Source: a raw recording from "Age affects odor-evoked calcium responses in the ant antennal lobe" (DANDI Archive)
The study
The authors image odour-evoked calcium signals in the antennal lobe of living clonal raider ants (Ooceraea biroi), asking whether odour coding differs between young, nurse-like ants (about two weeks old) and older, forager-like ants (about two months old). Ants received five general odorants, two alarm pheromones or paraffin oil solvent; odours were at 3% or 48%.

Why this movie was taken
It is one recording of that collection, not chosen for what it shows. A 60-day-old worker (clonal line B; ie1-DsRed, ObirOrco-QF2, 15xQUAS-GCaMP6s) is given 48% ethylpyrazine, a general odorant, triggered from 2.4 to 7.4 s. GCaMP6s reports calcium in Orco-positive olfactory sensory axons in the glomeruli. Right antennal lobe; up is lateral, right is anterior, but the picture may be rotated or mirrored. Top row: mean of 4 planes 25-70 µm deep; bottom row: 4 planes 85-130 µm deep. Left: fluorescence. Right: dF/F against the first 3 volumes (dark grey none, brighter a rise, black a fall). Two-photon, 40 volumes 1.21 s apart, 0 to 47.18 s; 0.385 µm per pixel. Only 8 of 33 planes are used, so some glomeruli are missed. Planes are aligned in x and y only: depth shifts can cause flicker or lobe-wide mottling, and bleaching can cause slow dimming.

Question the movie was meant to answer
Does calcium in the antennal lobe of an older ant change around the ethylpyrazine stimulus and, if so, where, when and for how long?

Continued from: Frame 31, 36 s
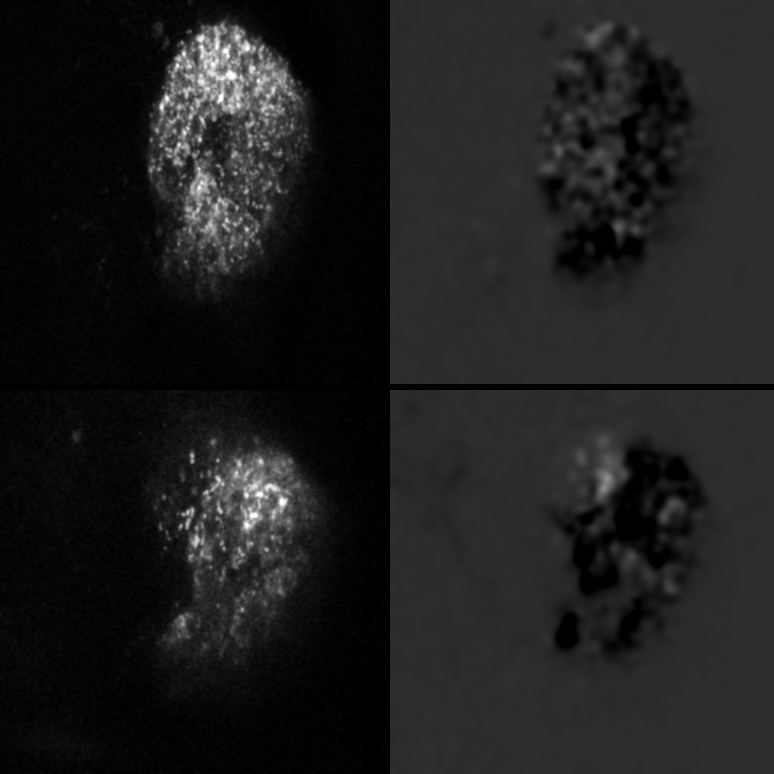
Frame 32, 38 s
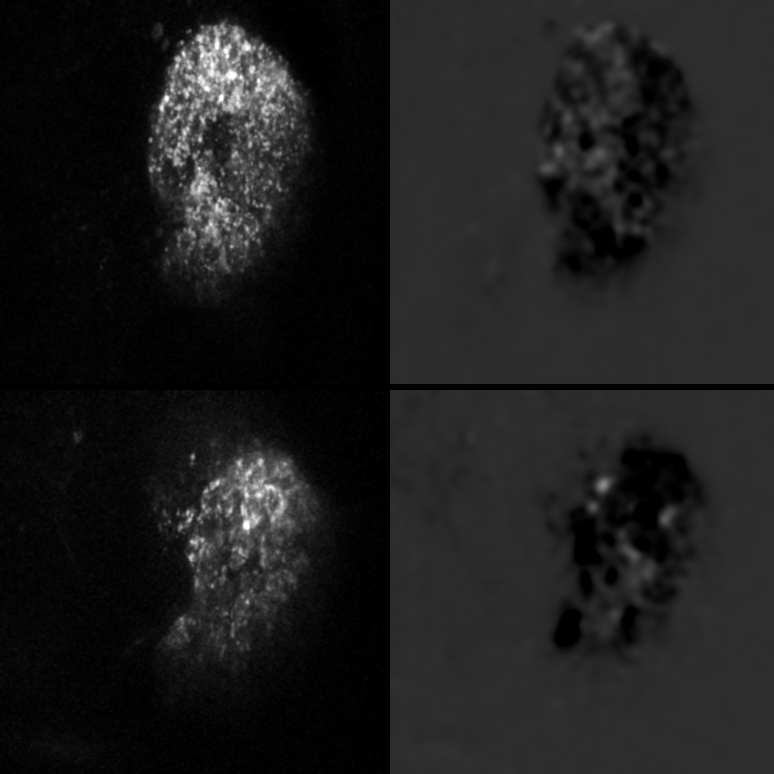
The deep part of the lobe has probably begun another excursion, about 30 seconds after ethylpyrazine ends. The deep axons change abruptly: scattered terminals at the lateral edge leave view, shrinking their cluster of rises to a small spot, while terminals inside form a finer mesh. The superficial axons change much less; their speckle softens slightly and the medial end stays dim. The deep lobe also moved before the superficial lobe at 8 s, so this may be a movement that starts partway through a volume scanned from the surface down. The excursions fall about 8 to 11 seconds apart, so a loosely rhythmic drive, perhaps haemolymph pumping or gut muscle, is plausible.

The compact anterior patch narrows abruptly because its outline shifts in the planes, yet its core stays more than 30% above baseline while the deep lobe averages about 22% below. As at 29 s, movement trims this group of axons without removing its rise, so sustained calcium from a late odour response remains the better reading. Falls at the separate cluster and lateral-anterior rim persist, so bleaching may contribute there.

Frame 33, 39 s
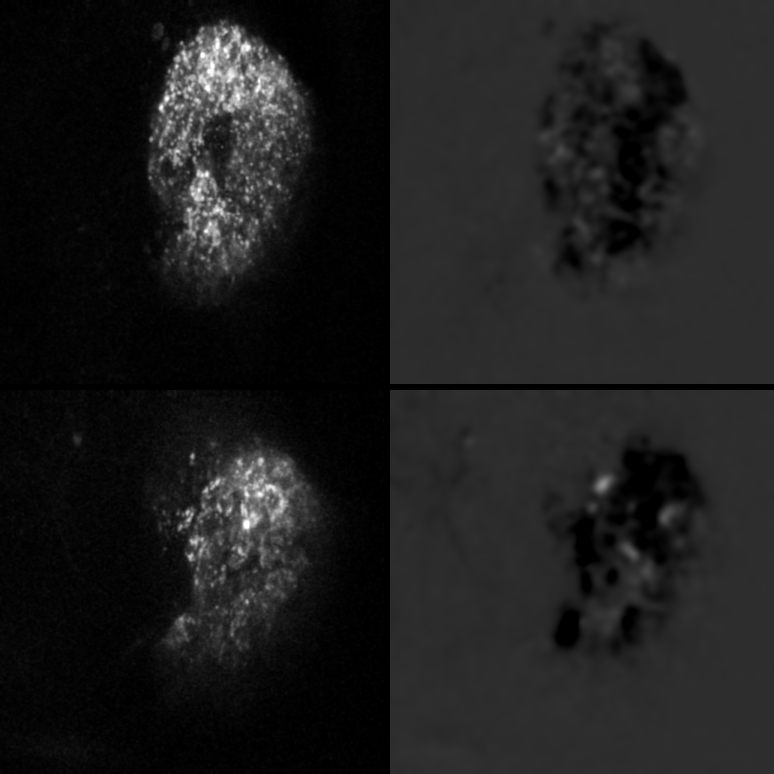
The lobe has probably gone further into its excursion instead of springing back, and the deep anterior axons keep part of their rise about 31 seconds after ethylpyrazine ends. Superficially, the medial end now regains more than half its lost signal, the axon-poor pocket widens, and scattered falls beside it merge into a broad band while rises elsewhere soften. This closely matches 18 and 29 s: the superficial axons had hardly moved at 38 s because the movement was still under way. The loose rhythm of roughly 8 to 11 seconds still holds.

The deep axons change much less, having already shifted at 38 s. If each volume is scanned from the surface down, the movement may have begun partway through the previous one.

The deep anterior patch broadens slightly again, so its narrowing at 38 s was movement and not a sudden loss of calcium. Its core changes little between the two volumes and remains above baseline, while the separate cluster's fall persists.

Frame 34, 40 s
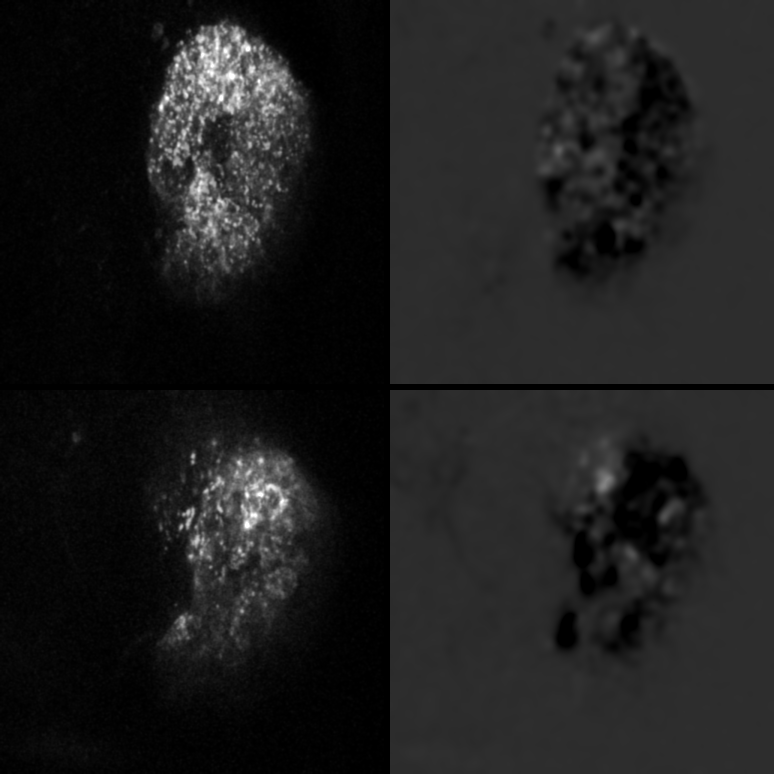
The lobe has probably sprung back from its excursion, and the deep anterior axons are still about 16% above baseline nearly 33 seconds after ethylpyrazine ends. Superficially, the broad fall beside the axon-poor pocket breaks into small spots and the medial end drops well below baseline again. This repeats the returns at 19 and 30 s. The excursion touched two volumes, as at 8 to 10 s, and both depths now return together, which fits a movement that began partway through the 38 s volume.

In the deep lobe, scattered terminals at the lateral edge return and their rises spread from a spot into a cluster, while falls merge beside them. A rounded, glomerulus-like group of terminals near the anterior-medial edge stays in view without a clear dF/F rise, so not every deep glomerulus shares the anterior patch's change. The patch and the separate cluster's fall persist; sustained calcium remains likelier for the patch, and displacement or bleaching for the fall.

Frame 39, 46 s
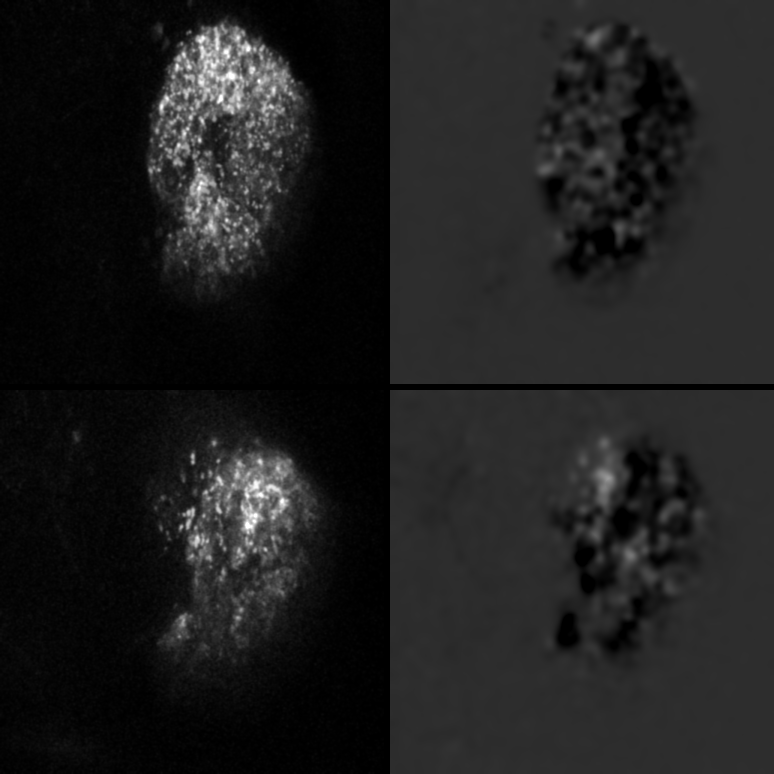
The deep part of the lobe has probably shifted again, this time gradually, and the deep anterior axons remain slightly above baseline nearly 39 seconds after ethylpyrazine ends. The deep axons barely change through 42 s; then the merged fall through their core breaks into separate spots, and over the next volumes the deep lobe recovers from about 17% to 9% below baseline as rises spread among the spots by 46 s. Bleaching cannot reverse like this, so it explains little of the core loss I linked to it at 36 s. Release from suppressed firing could restore signal, but the fine pattern of terminals changes as well, which favours different axons entering the planes.

The superficial axons change much less, and their medial end stays dim, so this looks more like deep deformation than the earlier excursions.

The compact anterior patch is about 16% above baseline but no longer stands out as clearly, because its surroundings have brightened. Part of its calcium may have cleared, although the deep shift prevents a clean measure of decay. The separate cluster's fall persists without tracking the stimulus.

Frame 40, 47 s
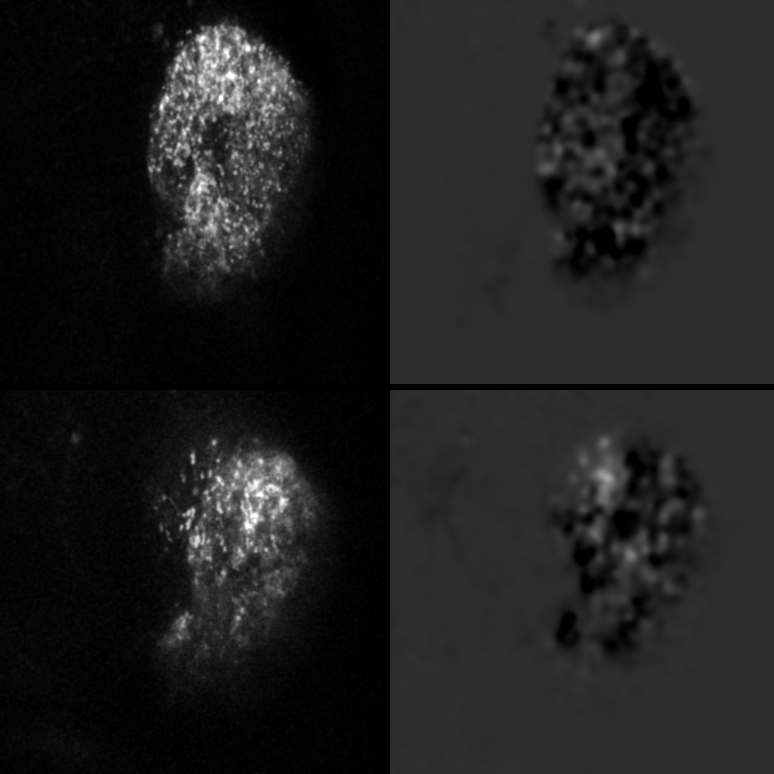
The sensory axons hold nearly the same state in this last volume, and the deep anterior patch is still about 15% above baseline almost 40 seconds after ethylpyrazine ends. The deep rises and falls that appeared after 42 s keep their places, so the terminals brought into view by that shift have probably stayed there. The separate cluster remains mostly below baseline. Superficially, the medial end stays dim, and small falls along the anterior rim deepen no more than ordinary flicker. No new excursion occurs, but only about 8 seconds have passed since the last, so the loose rhythm is not tested.

For this older ant, most of the recorded change fits movement, but one compact group of deep axons probably responded to ethylpyrazine, weakly, a few seconds late and for much of the recording. Its overlap with a strong response to the same odour in this ant's other recording supports that. Without steadier depth, a solvent comparison and the omitted planes, the size and duration of the response, and whether other glomeruli joined it, remain uncertain.

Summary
Ethylpyrazine should open receptor-Orco channels in antennal sensory neurons, whose spikes then admit calcium into axon terminals sorted into glomeruli, where GCaMP6s reports it. Projection neurons and interneurons, which carry and shape the output, are unlabelled.

At 0 s the axons outline a finely textured superficial lobe around an axon-poor pocket, with coarser deep terminals and a separate small cluster. From 2 to 7 s, during the odour, no glomerulus-sized group brightens clearly; a weak deep lateral patch was already raised at odour onset and vanishes when the lobe shifts at 8 s.

The lobe jumps at about 8 to 10 s and largely returns at 11 s. A compact deep anterior patch, about 7 µm across, then stands out at roughly 20% above baseline, reaches about 39% by 17 s, and remains raised to the end while the rest of the deep lobe sinks. Elsewhere interleaved rises and falls build through 17 s and largely reverse in brief excursions at 18, 29 and 38–39 s. The deep terminals shift again, gradually, after 42 s. Mixed, partly reversible changes across both depths fit movement better than odour-driven calcium, with bleaching possibly adding to the losses.

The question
The movie answers this in part: probably yes, in one small place. Nothing clear happens during the stimulus. A compact group of deep anterior axons brightens from about 10 to 11 s, roughly 8 s after the trigger and 3 s after offset, holds its strongest rise from 17 to 24 s, and is still about 15% up at 47 s. Three things favour calcium over displacement. At 11 to 13 s the surrounding deep axons look almost as they did during the odour, yet this spot alone rises strongly. Its core survives the excursions at 18, 29 and 38–39 s that shrink the lateral rises to a spot. And in another recording of this ant with the same odour, an overlapping group responded several times more strongly, from about 7 s, and stayed bright for about 40 s. I hold this with moderate confidence, because depth also shifted as the patch appeared and no solvent recording was compared. Weak, masked or suppressive responses elsewhere, or in the 25 omitted planes, remain possible. One ant says nothing about age.

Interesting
1. The probable response is late, weak and long-lasting. Odour may linger near the antenna, the neurons may keep firing, or calcium may clear slowly; in Drosophila, calcium in olfactory receptor axons can stay changed after odour offset (PMC5960692). Propionic acid also drove a strong, long deep response close beside this group in the same ant, so broad tuning or an effect of the air stream is possible. Solvent trials and antennal spike recordings would separate these.

2. The lobe makes excursions at about 8–10, 18, 29 and 38–39 s. Haemolymph pumping, gut or antennal muscle could drive them. I am fairly confident of the movement but not of its cause or rhythm, because 1.21 s sampling could alias a faster cycle. Fast imaging with simultaneous video of heart, gut and antennae would test this.

3. The separate deep cluster falls by 10 s, partly recovers, then stays below baseline, strongly so by 25 s. This could be reduced firing in one glomerulus, but displacement is likelier, since the fall deepens in each excursion and bleaching may add to it. Confidence in suppression is low; depth-corrected volumes and a calcium-insensitive co-label would separate them.

